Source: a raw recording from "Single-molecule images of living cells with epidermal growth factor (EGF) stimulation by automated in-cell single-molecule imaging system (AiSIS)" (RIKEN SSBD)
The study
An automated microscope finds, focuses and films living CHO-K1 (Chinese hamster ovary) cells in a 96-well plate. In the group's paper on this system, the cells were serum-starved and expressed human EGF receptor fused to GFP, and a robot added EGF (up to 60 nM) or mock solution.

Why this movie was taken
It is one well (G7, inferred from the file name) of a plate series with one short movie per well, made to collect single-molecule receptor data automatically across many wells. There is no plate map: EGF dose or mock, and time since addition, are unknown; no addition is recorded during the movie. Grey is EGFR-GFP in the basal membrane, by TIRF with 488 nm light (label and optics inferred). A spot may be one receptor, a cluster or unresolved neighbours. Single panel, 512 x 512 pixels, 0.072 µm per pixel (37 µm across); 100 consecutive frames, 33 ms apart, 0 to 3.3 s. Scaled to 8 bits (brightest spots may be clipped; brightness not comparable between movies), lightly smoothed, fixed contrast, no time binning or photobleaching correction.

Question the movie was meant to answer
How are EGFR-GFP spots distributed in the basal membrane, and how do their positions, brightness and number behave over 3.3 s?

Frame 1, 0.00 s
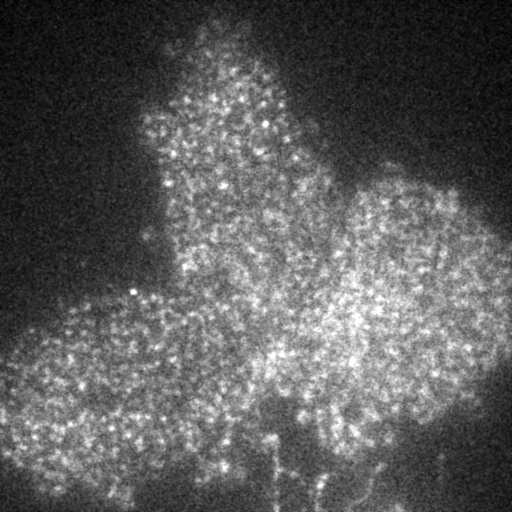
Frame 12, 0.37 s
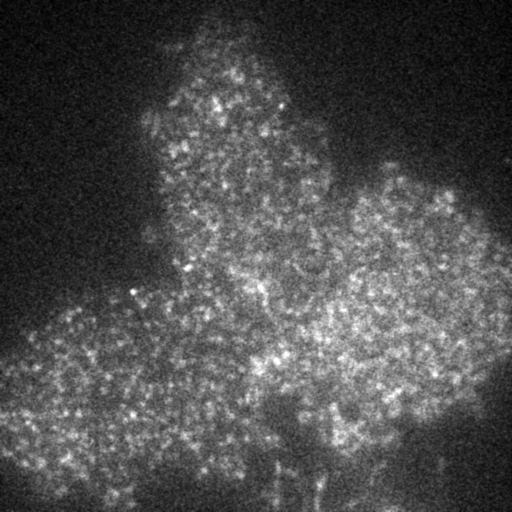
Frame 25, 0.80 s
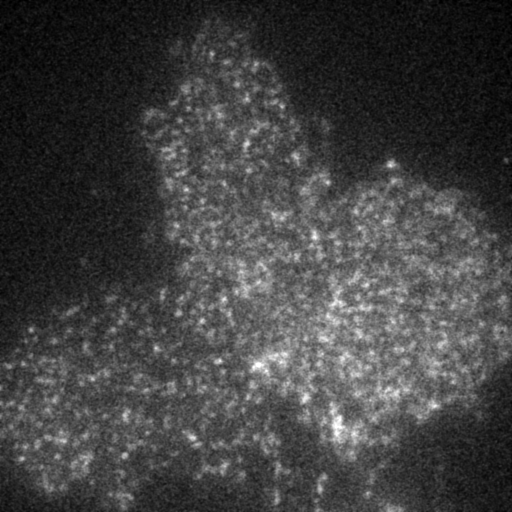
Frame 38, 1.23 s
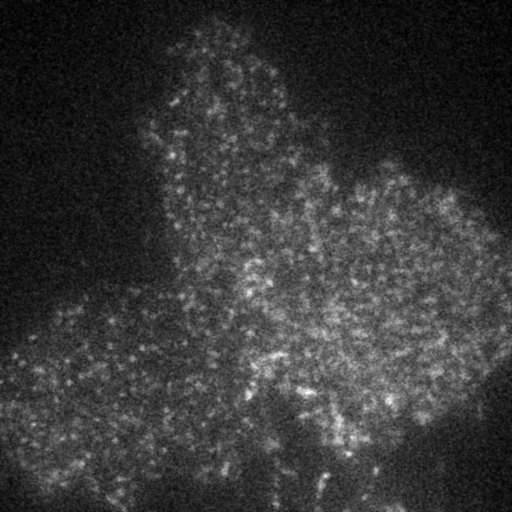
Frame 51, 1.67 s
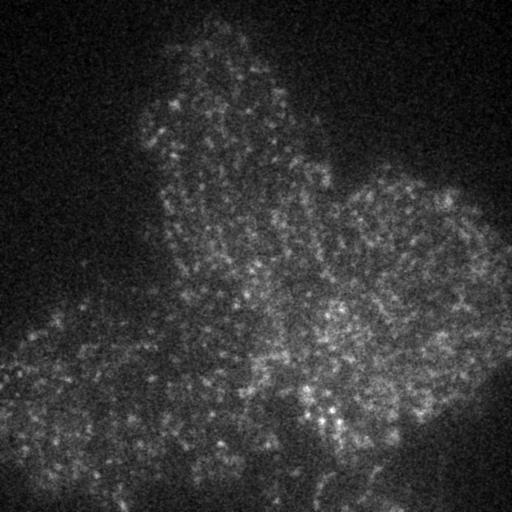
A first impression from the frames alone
EGFR-GFP outlasts bleaching at cell rims, as if unbleached receptors flow in from the upper membrane. Seen: receptors fill each lobe fairly evenly at the start, but late frames show a receptor-rich rim around a dimmer interior. The notes measured about 45-65% of signal kept in the outer micrometre against 31-35% deep inside. Known: TIRF bleaches mainly the basal membrane, and EGFR diffusing at about 0.1-0.4 µm²/s can travel roughly 1-2 µm in 3 s, close to the rim's width. Inference: the cell edge is the entry point for fresh receptors from the dorsal membrane, so the movie may hold an unplanned dorsal-to-basal exchange measurement. A simple bright-centre beam does not explain everything, because the central junction still keeps relatively strong signal at the end. Weaker excitation of curved edges or scattered light remains possible. If real, every well in the plate series could yield an exchange rate.

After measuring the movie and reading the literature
Cell edges bleach more slowly; inflow not shown
In this 3.3-second movie the receptor signal fades more slowly at five of six free cell edges than in the middle; at the broad cell, where the effect is strong, it behaves like a slower fading rate at the edge rather than fresh receptors flowing in from above, while at the weak edges of the elongated cell the two cannot be told apart.

No fixed-cell, mock or second-well control could be opened, so the decisive test is missing. What follows concerns one movie with three lobes and six free margins.

EGFR-GFP in the basal membrane fades to about a third within 3.3 s. The first reader saw that free edges keep more signal and proposed that unbleached receptors diffuse in from the upper membrane.

The gradient is real at five of six margins but strong only at the broad cell's two, where the band 0.5-1.5 µm inside the edge keeps 0.49 and 0.56 of its signal against 0.31 and 0.38 deep inside. The other three gain only 0.05-0.08, two at about two standard errors, and top-left gains nothing. Resolved single-frame spots survive better at the same five rims, so averaging or glow is not the sole source. Drift, edge motion and clipping are too small.

Inflow is a poor account of the strong cases. Diffusing receptors should build a rim that starts thin and spreads. In the broad cell the difference is several micrometres wide by 0.6 s and the rim's fading rate then stays near half the interior's. With diffusion capped at 0.3 µm²/s, a fixed rate profile fits far better at both broad margins (36 vs 505; 18 vs 249) and at top-right (47 vs 76), marginally at top-left, and only equally at the two left margins. With diffusion unconstrained, inflow fits the left margins better, at 0.5-1 µm²/s; tracked spots give about 0.1. So inflow is disfavoured at three margins and undecided at two that show a rim. Tracks show no clear inward traffic but could have missed it.

Why edges fade more slowly is inferred. At both broad margins the outermost band has about half the brightness per emitter, as weaker excitation predicts, and the method recovered a two-fold difference in synthetic data. At the other four margins brightness is not reduced, which goes against weak excitation there. Haze outside the cells keeps 0.43-0.45 and can explain the left lobe but not the broad cell. A smooth beam field explains 30% of local loss and edge distance alone under 1%, because the junction also keeps signal.

The passages read of the source paper do not report this. PhotoGate is the nearest result opened: EGFR enters a bleached TIRF region from dark membrane. TOCCSL simulations treat the same confusion of light fall-off with diffusion. An exchange rate should not be derived from this movie.

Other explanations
1. Dorsal-to-basal influx as main cause (about 15%). FOR: ties or small gains at the 2 left margins; adding D=0.2 to haze improves left 40.5->33.2, adding D=0.5 to a fixed profile improves broad-upper 54->42, D=0.1 54->47; detections just outside/at the mask edge (-1 to 0 µm) drift inward 0.052±0.024 µm per 4 frames, about 2 SE and open to boundary selection. AGAINST: broad cell and top-right fits, timing and width above; the top lobe's advantage shrinks with time. Tracks, net crossings in/out: 12/18 at 0.5 µm, 16/12 at 1, 16/15 at 1.5, 12/8 at 2; births/deaths 0.89, 1.03, 0.73 in the bins from 0 to 1.5 µm vs 0.79-0.82 beyond 3 µm. This null carries little weight: roughly 6 net crossings would be expected in the broad cell (my estimate, not simulated).
2. Haze alone (about 15%). FOR: fits the left lobe (chi 40.5, 49 points). AGAINST: chi 790 in broad-upper; spots are also retained at 5 of 6 rims.
3. Smooth beam gradient (about 10%, likely a contributor). A quadratic field explains 30% of local loss, initial intensity 1%, edge distance alone 0.6% and with the field 33%. The low edge figure counts against any purely edge-based account; deep tissue at the cell-cell junction also keeps signal.
4. Drift, edge motion, clipping or frame artefacts: not at a size that could cause it.

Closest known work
Nearest: PMC5234080 PhotoGate (passages opened): unbleached EGFR-mNeonGreen diffuse from non-illuminated membrane into a bleached TIRF region; simulated flooding without a gate. Same principle as the proposed inflow; differs in using a laser-defined region, not natural cell edges. Left as new: only the edge-resolved retention in this well, which is not shown to be inflow.
PMC10257147 TOCCSL simulations (passages opened): intensity fall-off and diffusion at aperture edges both produce partial bleaching, the same ambiguity; not cell rims.
PMC6076334 (passages opened): same system and group; mean D 0.16 down to 0.065 µm²/s with EGF dose; no edge analysis in the passages read.
PMC6650801 (passages opened): EGFR-eGFP in CHO, D 0.11 falling to 0.07 µm²/s after EGF; cites 0.38 µm²/s from another group, above my 0.3 cap; no dorsal-basal exchange in the passages read.
PMC11236984, PMC6426843 (search abstracts only): uneven TIRF illumination as a quantification problem.

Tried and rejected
Track crossings, drift and birth/death ratios: inconclusive, underpowered. Lobe-wise influx, haze and fixed-rate fits, alone and combined, then margin-wise fits: split verdict by margin; all fits leave residuals, largest at top-left (64.5 for 35 points). In every margin the capped influx fit chose the largest allowed D (0.3). Beam polynomial vs edge distance: weak. Spot-step brightness: threshold-biased. Covariance brightness: validated on synthetic data, noisy in narrow bands. Another well: unavailable.

